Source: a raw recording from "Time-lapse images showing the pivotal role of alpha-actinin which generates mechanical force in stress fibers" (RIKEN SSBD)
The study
The authors express in mouse C2C12 myoblasts either an shRNA against all four isoforms of the actin crosslinker alpha-actinin (a knockdown, not a knockout) or a non-targeting shRNA. They record stress fibers by confocal time-lapse, GFP-actin by FRAP, and sparse cells by phase contrast on glass or 2.3 kPa polyacrylamide gel.

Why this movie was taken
It is one of several recordings for a single-cell migration assay comparing control and knockdown cells. This one shows non-targeting controls, seeded sparsely on fibronectin-coated glass and grown overnight. Single panel; grey is phase contrast (Nikon BioStation IM, 37 C, 5% CO2), with no fluorescence. 25 frames, 10 min apart, 0 to 240 min; 0.441 µm per pixel, field 353 x 265 µm; no printed clock or scale bar. No stimulus or drug is recorded. Seven focal planes 2 µm apart were taken; only the sharpest overall is shown, so parts may be out of focus. Contrast is fixed and bright halos can clip; drift and background are uncorrected. Stationary blurred rings or shading are probably out-of-focus material or optics, and whole-field brightness changes probably instrumental (both inferred). The recording was not chosen for its content and may be uneventful.

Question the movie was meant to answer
How do control cells on glass behave over 4 hours, in position and shape, as a reference for knockdown cells?

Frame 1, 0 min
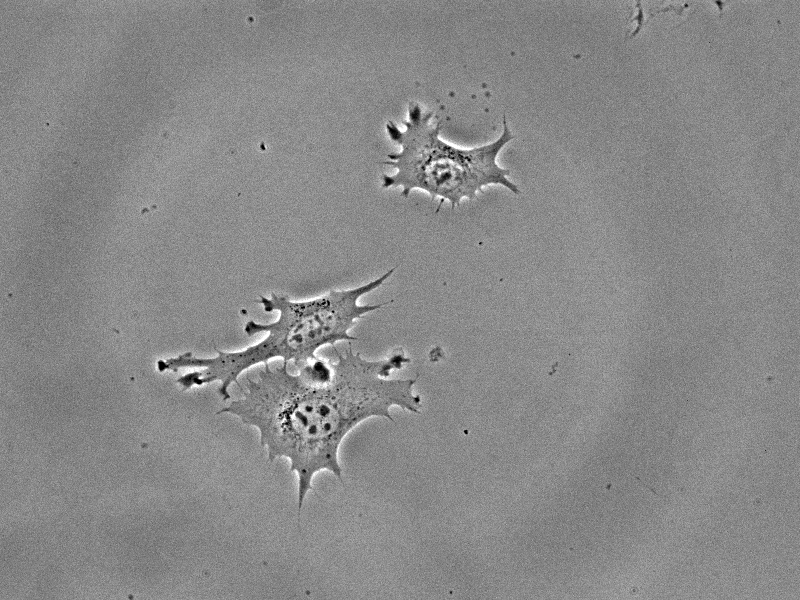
Three C2C12 myoblasts, undifferentiated muscle precursors, are well spread on fibronectin-coated glass: one alone, and two lying against each other. Myoblasts grip fibronectin through integrins, and actin polymerization pushes their edges out. Myosin II pulls on stress fibers, which alpha-actinin crosslinks and helps link to adhesions. Migration needs these forces to be unbalanced, with protrusion on one side and adhesion release on another. These controls should keep their alpha-actinin, so they provide the reference for how far cells move and reshape on a rigid surface.

The cells look anchored and under tension: their margins bow inward between pointed corners, as expected when a contractile cortex pulls between discrete adhesions, although neither stress fibers nor adhesions are resolved here. Several processes on the solitary cell and on the elongated upper cell of the pair end in dark, thick tips, probably ruffling or folded membrane, while other processes taper to fine points that could be retraction tails or stable anchors. Each flattened cell has a nucleus with dark nucleoli and granules clustered beside it, probably vesicles or lysosomes, and none is rounded for mitosis. The dark, haloed body between the paired cells could be a thick ruffle or debris. One frame cannot establish which end leads.

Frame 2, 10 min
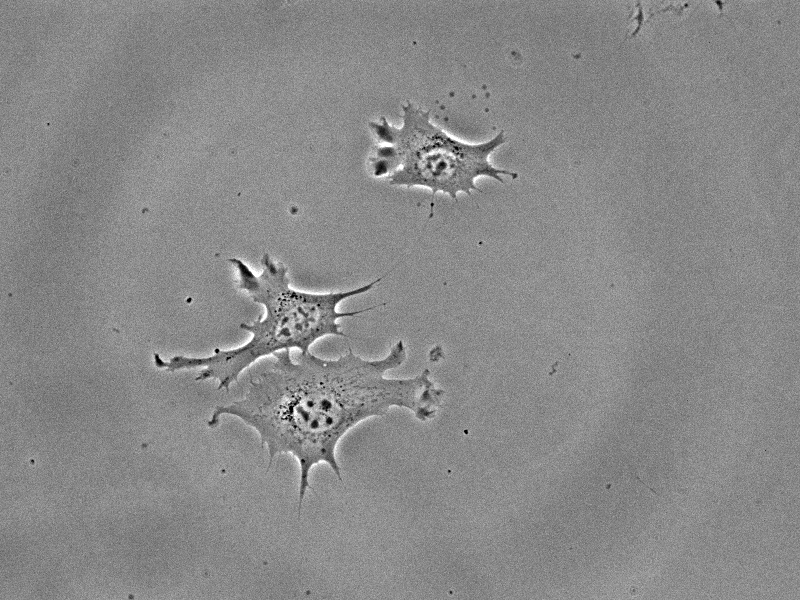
The upper cell of the pair has polarized and is moving away from its neighbour's side. It pushed out a broad, thick-tipped protrusion roughly 20 µm beyond its earlier short processes, probably driven by branched actin assembly. Its nucleus followed by about 7 µm, while the tapered processes on the opposite side thinned and the thick part of the longest drew in, leaving a fine strand out to about its old tip. That answers one earlier uncertainty: those fine points behave as trailing attachments, probably being peeled loose by myosin pull.

The solitary cell's nucleus shifts about 4-5 µm, also toward its thick-tipped side, where the tips have rearranged, and one opposite process has shortened. A short beaded fiber trails from its lower edge and points toward the upper paired cell's longest rear process. No link is resolved across the last stretch between them, so it is more likely a retraction fiber than a membrane tether.

The lower cell keeps its lower anchors while extending a ruffled arm sideways, and its nucleus shifts 2-3 µm toward the neighbour: mostly reshaping so far. The dark body between the pair has vanished, whether a collapsed ruffle or detached debris. The two cells still touch, although a gap between them has widened.

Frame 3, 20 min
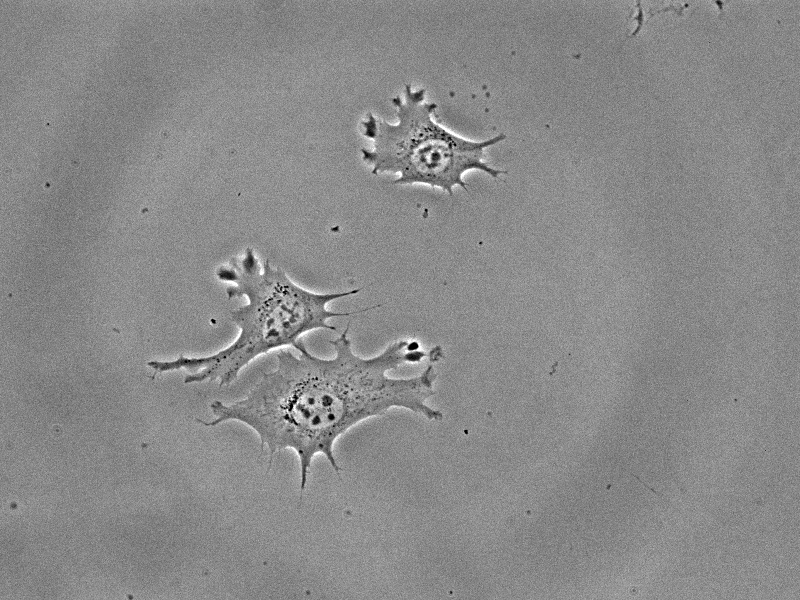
The upper paired myoblast keeps migrating away from its neighbour's side: its nucleus advances another 6-7 µm, while its front barely gains ground. Instead, the leading protrusion broadens into several thick lobes, so the body is catching up, probably as myosin contraction pulls it toward new front adhesions. Its longest rear process shortens by about 10 µm, but the finer one below keeps its tip nearly fixed, suggesting that rear adhesions release one by one. Its link to the lower cell has narrowed to fewer strands, yet contact persists.

The solitary cell now also looks polarized. Its thick-tipped edge advances about 6 µm and new ruffles form on top, while its nucleus follows by roughly 4-5 µm, the same step as before. Its trailing fiber has parted from the cell, leaving a small dark remnant on the glass, consistent with a broken retraction fiber.

The lower cell's nucleus creeps another 2 µm toward its neighbour, about 4 µm since the start. It lengthens its side arms and shortens its lowest spike, so most of its protrusion and retraction is still reshaping rather than net movement.

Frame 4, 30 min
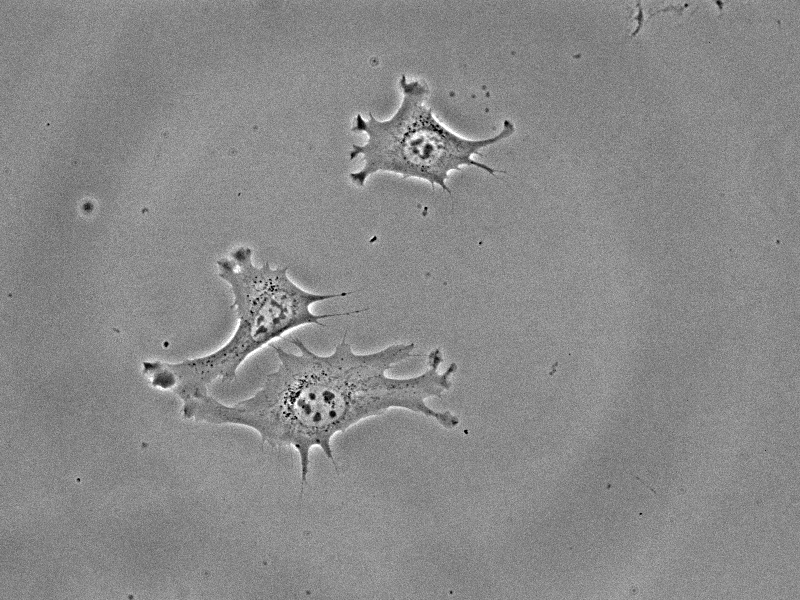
The solitary myoblast keeps an even pace: its nucleus again moves about 5 µm, behind a front that has sorted into separate thick-tipped lobes with inward-curving margins between them, as if tension were pulling between new adhesions. Its rear is not simply letting go, though. One tapered process keeps its tip fixed, while the other lengthens by several micrometres and gains a thick tip, probably renewed protrusion competing with the front.

The upper paired cell's nucleus advances about 5 µm and its rear processes shorten a little, but its front lobes merge rather than advance. Its long side arm widens into a sheet with a thick, dark tip, so protrusion is now split between two ends.

The lower cell stretches from both ends, which fits opposing traction that largely cancels along that axis. Its nucleus still creeps sideways toward the retreating neighbour, about 6 µm in 30 minutes. Its lengthening arm now meets its neighbour's widened arm, a new contact (or overlap), even as the central link thins to fine strands. The pair is therefore rearranging its contacts rather than simply separating.

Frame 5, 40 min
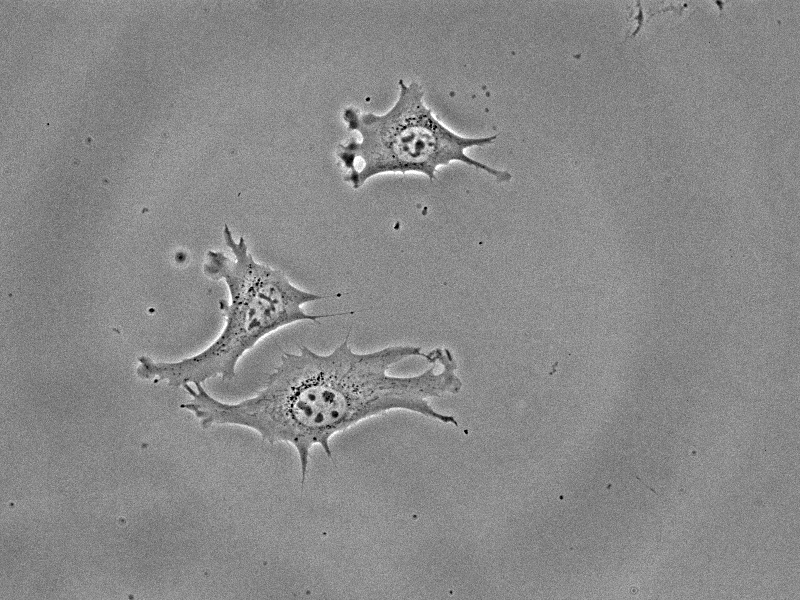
The pair of myoblasts is coming apart. The thin central strands have parted, and the broad contact made at 30 min has opened into a gap bridged only by short, finger-like strands, so that contact was transient. The upper cell's side arm has lost its thick sheet, while its front sends out a pointed, forked protrusion about 10 µm long beside a ruffled lobe. Its nucleus advances about 5 µm the same way, so the competition between two protruding ends now favours the original front. Its rear tips stay almost fixed as the body withdraws, leaving fine retraction fibers.

The solitary cell's nucleus also moves about 4-5 µm toward its ruffling front. Its two rear processes swap behaviour: the recently thick-tipped one shortens and tapers, while the fixed one gains a blunt tip. Rear protrusion therefore seems short-lived.

The lower cell's nucleus has stopped creeping toward its neighbour. On its far side, neighbouring protrusions converge on a small textured deposit that was already on the glass at 0 min, enclosing an oval gap. The closed rim may therefore be two arms meeting at an obstacle or foothold rather than the start of a lamella; the arm below tapers.

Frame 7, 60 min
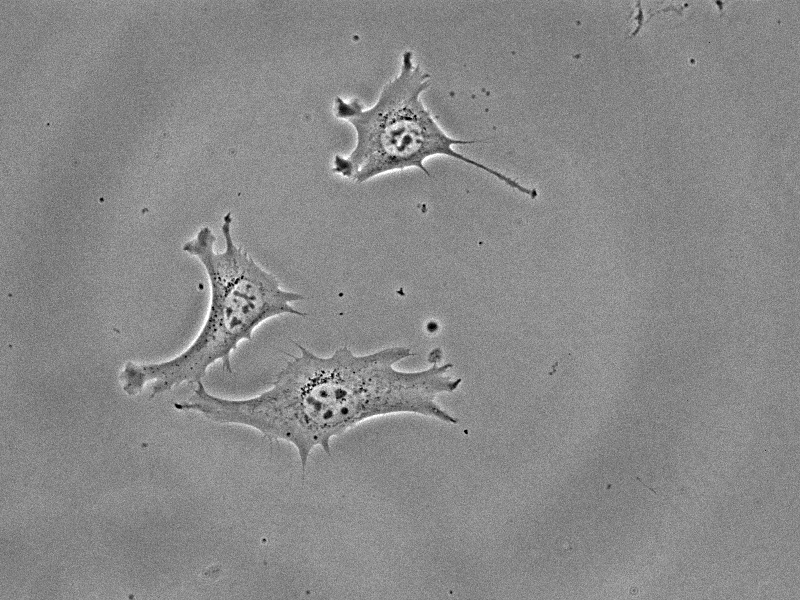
The paired cells are now being drawn toward opposite sides. The upper cell's nucleus advances about 10 µm, faster in the last 10 minutes, as its two fine rear fibers disconnect and recoil. They leave dark dots on the glass, probably membrane or adhesion remnants. Its front lobe and side arm still extend, so rear release may have freed the body to follow.

The lower cell changes course. Its nucleus, which had crept toward its neighbour for the first 30 minutes, now shifts about 5 µm away along the cell's long axis, without clear gain at its far edge. Its far arms have let go of the textured deposit, leaving it outside the cell and reopening the oval gap, so that link was transient. Its near arm still seems to touch the neighbour's, so separation is incomplete.

The solitary cell's nucleus moves about 6 µm forward while its front lobes collapse and re-form and a new protrusion extends sideways. Yet its blunt-tipped rear process grows outward by about 14 µm, too far for passive stretching behind a fixed tip. Rear protrusion is therefore not always short-lived, and probably still opposes the front.

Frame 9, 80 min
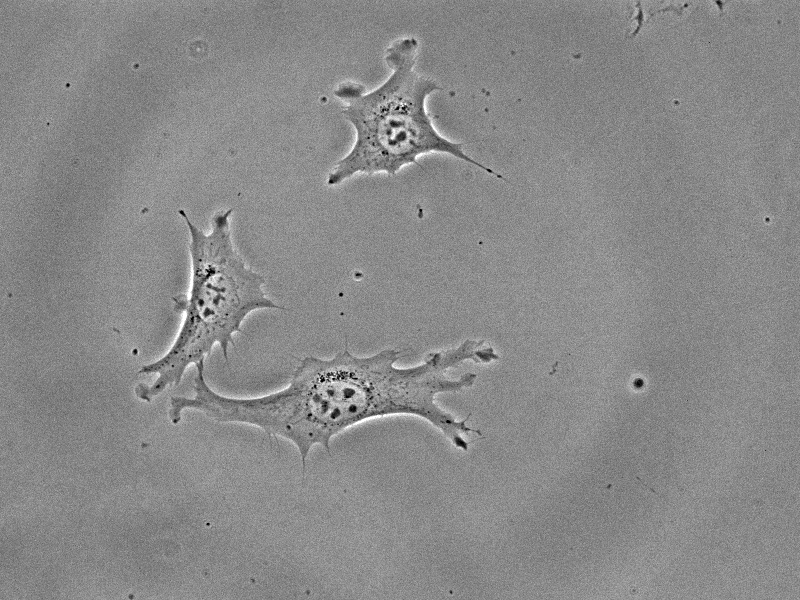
The upper paired myoblast keeps migrating after its rear release: its nucleus covers about 12-13 µm in 20 minutes and its remaining rear points draw in by roughly 10 µm. Its outward-pointing front gains only a few micrometres, and its ruffled side arm pulls back, so the body is probably being hauled by contraction more than the front is growing. A small new ruffle appears on its concave flank, facing the direction of travel.

The lower cell now moves the opposite way, its nucleus shifting about 3-4 µm behind three diverging arms, the uppermost about 20 µm longer. That arm spreads across the textured deposit it had let go of earlier and continues beyond it, so the deposit is no lasting barrier and may even offer a foothold. A fine process still touches the neighbour, and its lower spike stays anchored.

The solitary cell's rear process shortens by about 16 µm, so its outgrowth was temporary. Yet its nucleus moves only about 3-4 µm while its front lobes collapse and rebuild, so losing a rear extension need not speed the body.

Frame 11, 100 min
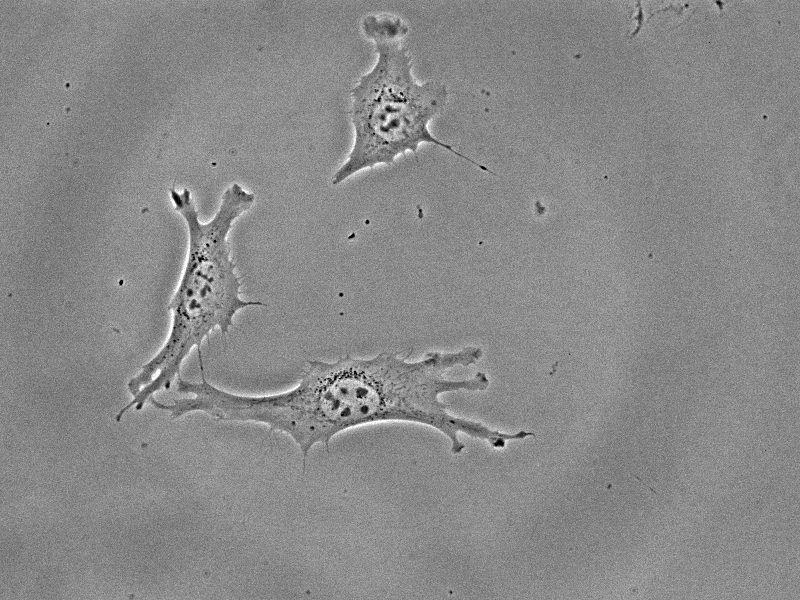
The upper paired myoblast is being stretched between opposing ends, so its nucleus slows to about 7 µm in 20 minutes, half the previous rate. Its front splits into two thick-tipped arms, 8-13 µm longer, and its flank ruffle disappears. Its opposite end first ruffles, then forks and reaches about 15 µm further, where it touches or overlaps the lower cell's tip. A fine thread between the cells has drawn out longer and straight, probably a tether under tension, so separation has partly reversed at the margins even as the nuclei move apart.

The lower cell's nucleus shifts another 5 µm away. Leadership passes between its arms: the uppermost shortens, while the lowest advances nearly 30 µm and leaves a side branch behind, so competition among protrusions is unresolved.

The solitary cell's nucleus moves 6-7 µm. Its front thins to points, then rebuilds as a broad ruffle, and its competing side lobe is lost. Both rear tips stay nearly fixed, one on a thin fiber, so the body advances without full rear release.

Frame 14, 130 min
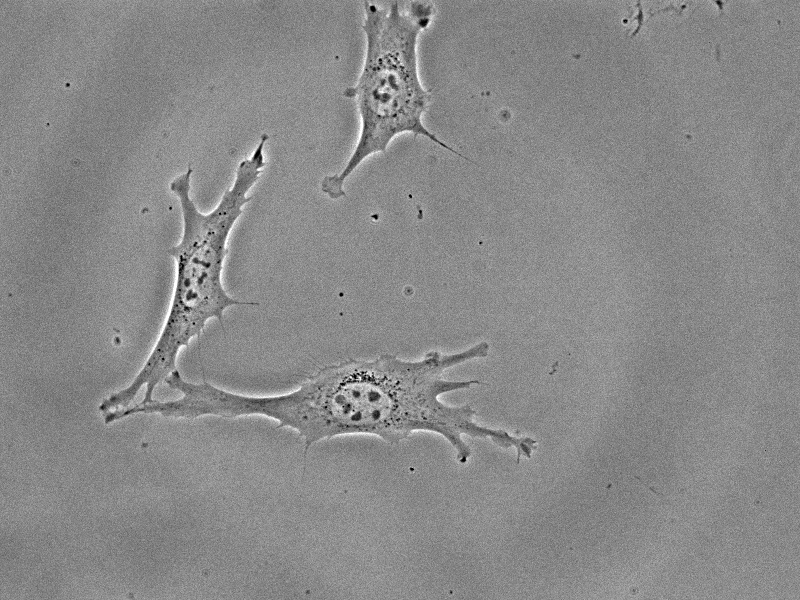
The upper paired myoblast is now spending its effort on stretching rather than moving. Its nucleus advances only about 6 µm in 30 minutes, while the front arm nearer the solitary cell lengthens by roughly 25 µm. That arm's tip passes from a thick, spiked ruffle to a flat fan and then a dark point, probably successive rounds of actin-driven protrusion, spreading and collapse. The opposite end also reaches a few micrometres outward, so traction is probably nearly balanced.

The lower cell's near arm grows about 20 µm along the glass to meet or overlap that end, extending the contact, while the thread between the cells thins. Its nucleus still moves about 6 µm away, although its far arms make little lasting gain.

The solitary cell's nucleus moves about 13 µm, nearly all of it by 120 min, as its front reaches and crosses the field edge, and then almost pauses. Its thin rear fiber gives way gradually, its tip creeping in by about 9 µm over the interval and its dark bead drawing into the thicker part by 130 min, while the other rear tip spreads a small ruffle. Rear slippage thus accompanies the advance but does not sustain it.

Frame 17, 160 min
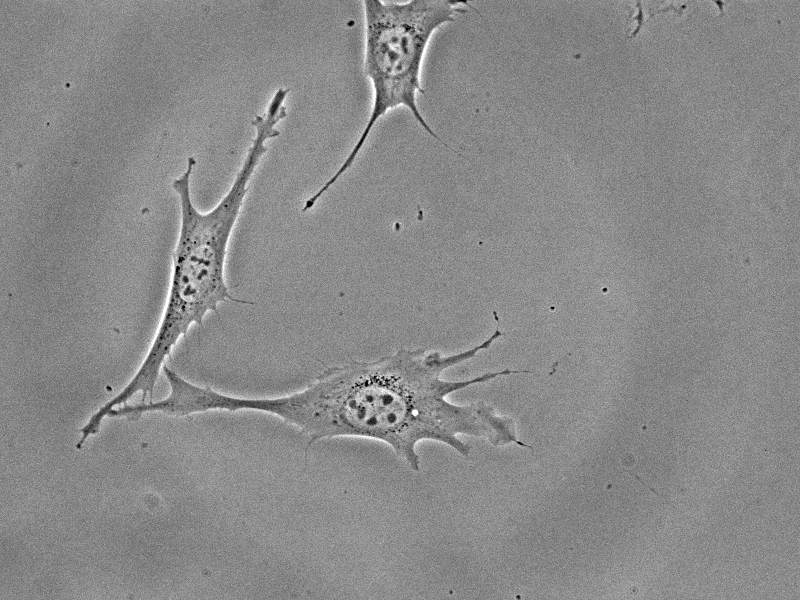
The upper paired myoblast is now stretching almost without moving. Its front arm gains about 23 µm, mostly after 140 min, and its opposite end about 19 µm, while the nucleus shifts only 1-2 µm. This supports nearly balanced traction. The front tip again spreads into a flat fan, then folds into a thick, spiked ruffle, but this time farther out.

The solitary myoblast speeds up, its nucleus advancing about 18 µm. One rear tip stays fixed, while the other ruffles and extends about 15 µm backward before thinning and recoiling slightly. Full rear release is therefore not needed for advance. The out-of-field front is probably pulling harder than the rear, whose process lengthens both by body withdrawal and by its own protrusion.

The lower cell's nucleus moves about 6 µm farther away while its near arm stays in contact and thins, probably under tension. Its middle far arm lengthens by about 20 µm to a fine point. Its lowest collapses to a thin strand, then regrows a broad sheet behind a nearly fixed tip, suggesting that an adhesion outlasted the collapse.

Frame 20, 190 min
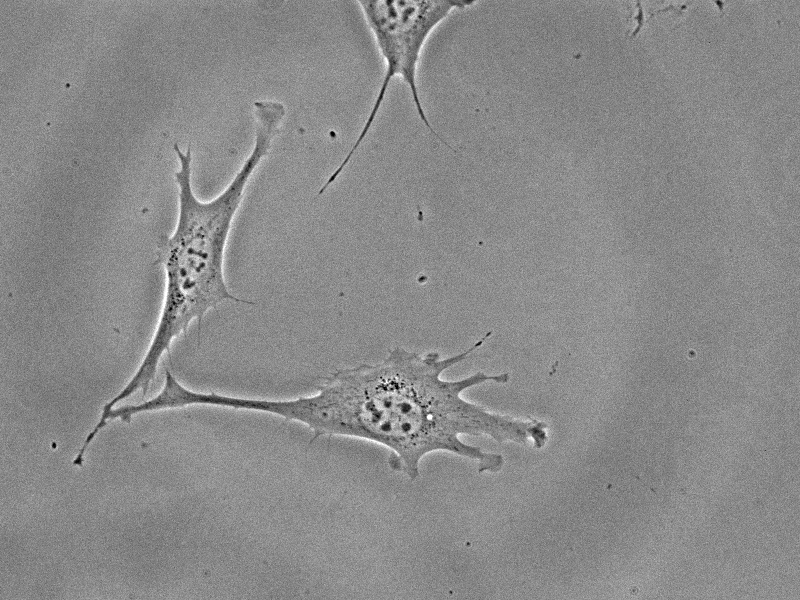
The upper paired myoblast shifts protrusion between its two front arms while its body barely moves. Its long arm, after 60 minutes of growth, retracts about 22 µm by 180 min, as the shorter arm first swells into a broad paddle and then ruffles. The pattern then reverses: the short arm thins to a fork, and the long one regains about 14 µm behind a flat fan. The nucleus moves only 2-3 µm and does not recoil, so the long arm's tip was probably not the main anchor; adhesions nearer the body may hold it.

The solitary cell keeps moving, its nucleus advancing roughly 16 µm and partly leaving the field. Its longer rear process thins as the tip creeps forward about 9 µm, slower than the body, while the other tip stays fixed. This fits gradual rear slippage.

The lower cell's nucleus shifts another 8 µm away, its near arm still in contact. Its upper two far arms shorten, but a lower spike grows about 14 µm and blunts, so leadership keeps changing without reversing direction.

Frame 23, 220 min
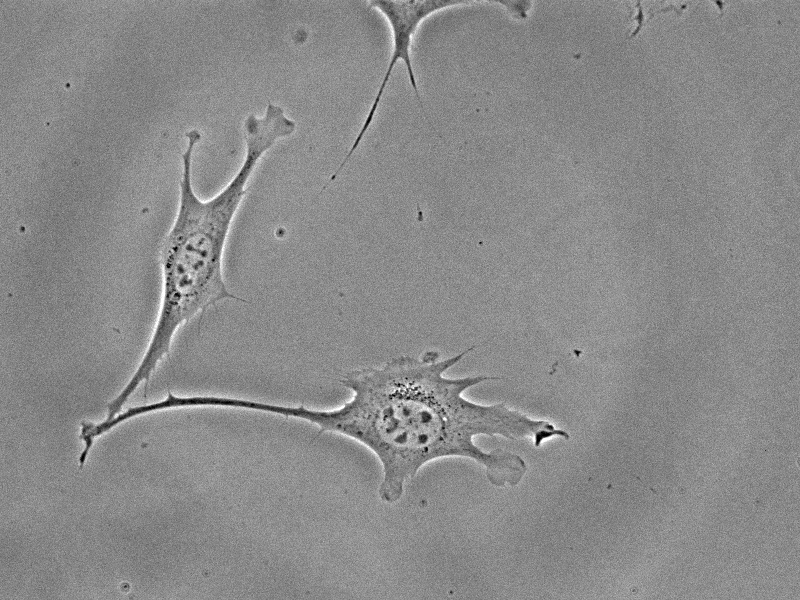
The lower myoblast is now the more effective migrant of the former pair. Its nucleus advances about 9 µm away from its neighbour at an even pace of about 3 µm per 10 minutes. The middle and lowest far protrusions each gain about 10 µm as they retract, fold and spread again, while the upper two taper. Its near arm drains to a dark, bowed cord and the side spike shrinks, but the end remains attached: the body is probably pulling material and tension from a rear that will not release. The cord now seems to run into the outermost tip of the shared contact, so that tip may not be the upper cell's, as I had assumed.

The upper cell's nucleus stays put. Its short arm spreads and gains about 9 µm by 200 min, then gives back roughly half, while the long arm cycles from fan to dark ruffle to broader fan without lasting gain.

The solitary cell's visible rear advances about 8 µm. One rear process shortens; the other thins behind a fixed tip, so slippage has paused there. A side arm reaches about 25 µm farther along the field edge.

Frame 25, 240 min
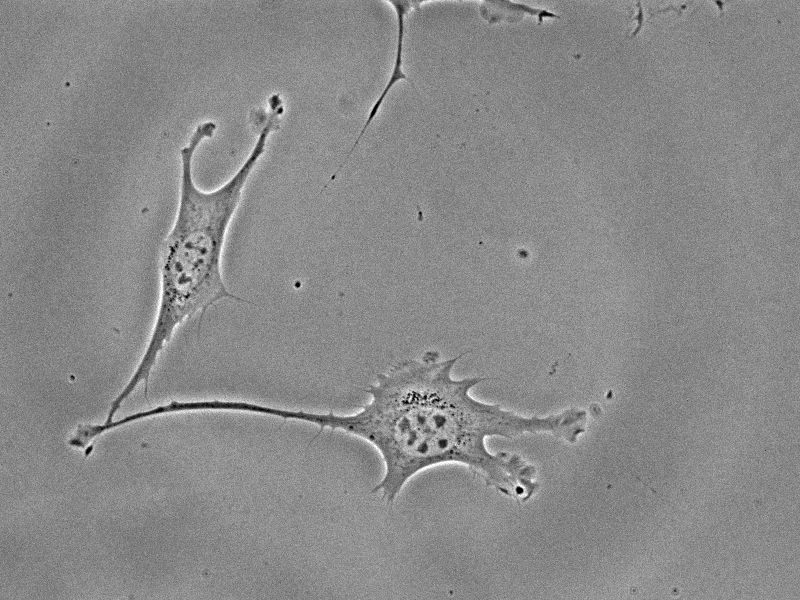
The lower myoblast is still migrating against a rear that will not release, now at its fastest. Its nucleus advances about 8 µm in 20 minutes, while the middle far arm gains about 11 µm and the lowest about 6 µm. The middle arm first thins, then re-spreads as a ruffle. The near arm stays attached as a thin cord, and its distal end trades a dark spike for a ruffle spreading about 6 µm backward, so this rear is probably re-adhering. The upper cell's tail now ends on the cord, supporting my reassignment of the outermost tip to the lower cell.

The upper cell's nucleus stays put as its long arm collapses from a fan to a thin, dark-tipped process and its short arm hooks sideways with a new ruffle.

The solitary cell's body has nearly left, drawing its rear into a thin tail with a fixed tip, while its side arm gains about 13 µm.

Over four hours, these controls protrude continually, yet protrusion alone does not predict displacement, which probably depends on how traction is balanced between ends: the upper cell moved early and stalled, while the lower cell turned late and persisted.

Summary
These C2C12 myoblasts migrate mesenchymally: edges protrude and ruffle, probably through actin assembly on integrin adhesions, and myosin contraction presumably hauls the body forward against the rear. None of these molecules is visible here. All three cells protruded throughout, but moved at different times. The upper paired cell polarized by 10 min and moved its nucleus about 45 µm by 80 min, including its fastest step just after its rear fibers had released by 60 min. It then stretched between a forked front and a long tail, and its nucleus almost stopped after 130 min. The lower cell first crept about 6 µm toward its retreating neighbour, then, after their broad contact at 30 min opened, turned and moved persistently away, shifting leadership among several arms while its near arm drew out into a cord that never released. The solitary cell kept one heading but moved in spurts, slowest around 60-80 and 120-130 min and fastest at 140-160 min without full rear release, and had nearly left the field by 240 min. Its rear processes sometimes extended, slipped or held. No cell divided, and the pair never fully separated.

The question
The movie answers partly. These controls are motile and highly changeable in shape on glass. Net nuclear displacements are about 61 µm (upper) and 50 µm (lower) by 240 min, and 59 µm (solitary) by 160 min, roughly 12-22 µm/h. Comparing 0, 80, 160 and 240 min shows the upper cell slowing and the lower cell gaining speed, while compact, multi-cornered shapes become elongated or tailed. Two cells in other control recordings of the series moved only about 31-33 µm in four hours, so displacement varies widely among controls. As a reference this movie is limited: there are three cells, two in contact and therefore not independent or truly single, and one leaves the field. There is no knockdown comparison, so nothing here tests what alpha-actinin does.

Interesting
1. The pair's nuclei separate from about 40 to 130 µm while a marginal contact persists, and the lower cell turns away only after following its neighbour for 30 min. This could be contact inhibition of locomotion combined with a sticky rear; in neural crest cells, tension builds across the contact before colliding cells part (PMC5988567). But the solitary cell also moves away, so chance is possible. Confidence: low to moderate. Test: compare headings of many touching and isolated cells, and cut the contact by laser.

2. The lower cell's cord is bowed at 220-240 min, whereas a freely suspended tensed cord should be straight. It may be slack or held to the glass along its length, which weakens my tension interpretation. A cell in another control recording also ends with a thin, bent tail cord, so the shape is not peculiar to this pair. Confidence: high for the shape, low for the cause. Test: image paxillin by TIRF, measure traction on gel, and cut the cord to see whether it recoils.

3. The lower cell's perinuclear granules move from beside the nucleus, facing away from its eventual direction of travel (0-50 min), to its flank (from about 70 min on), while the nucleoli keep a broadly similar arrangement. The shift coincides with the cell's turn. It could mark centrosome or Golgi repositioning during polarization; myoblasts reorient their centrosomes when they migrate (PMC7593626). Confidence: moderate for the shift, low for the meaning. Test: label lysosomes, Golgi and centrosomes live, then perturb microtubules or dynein.

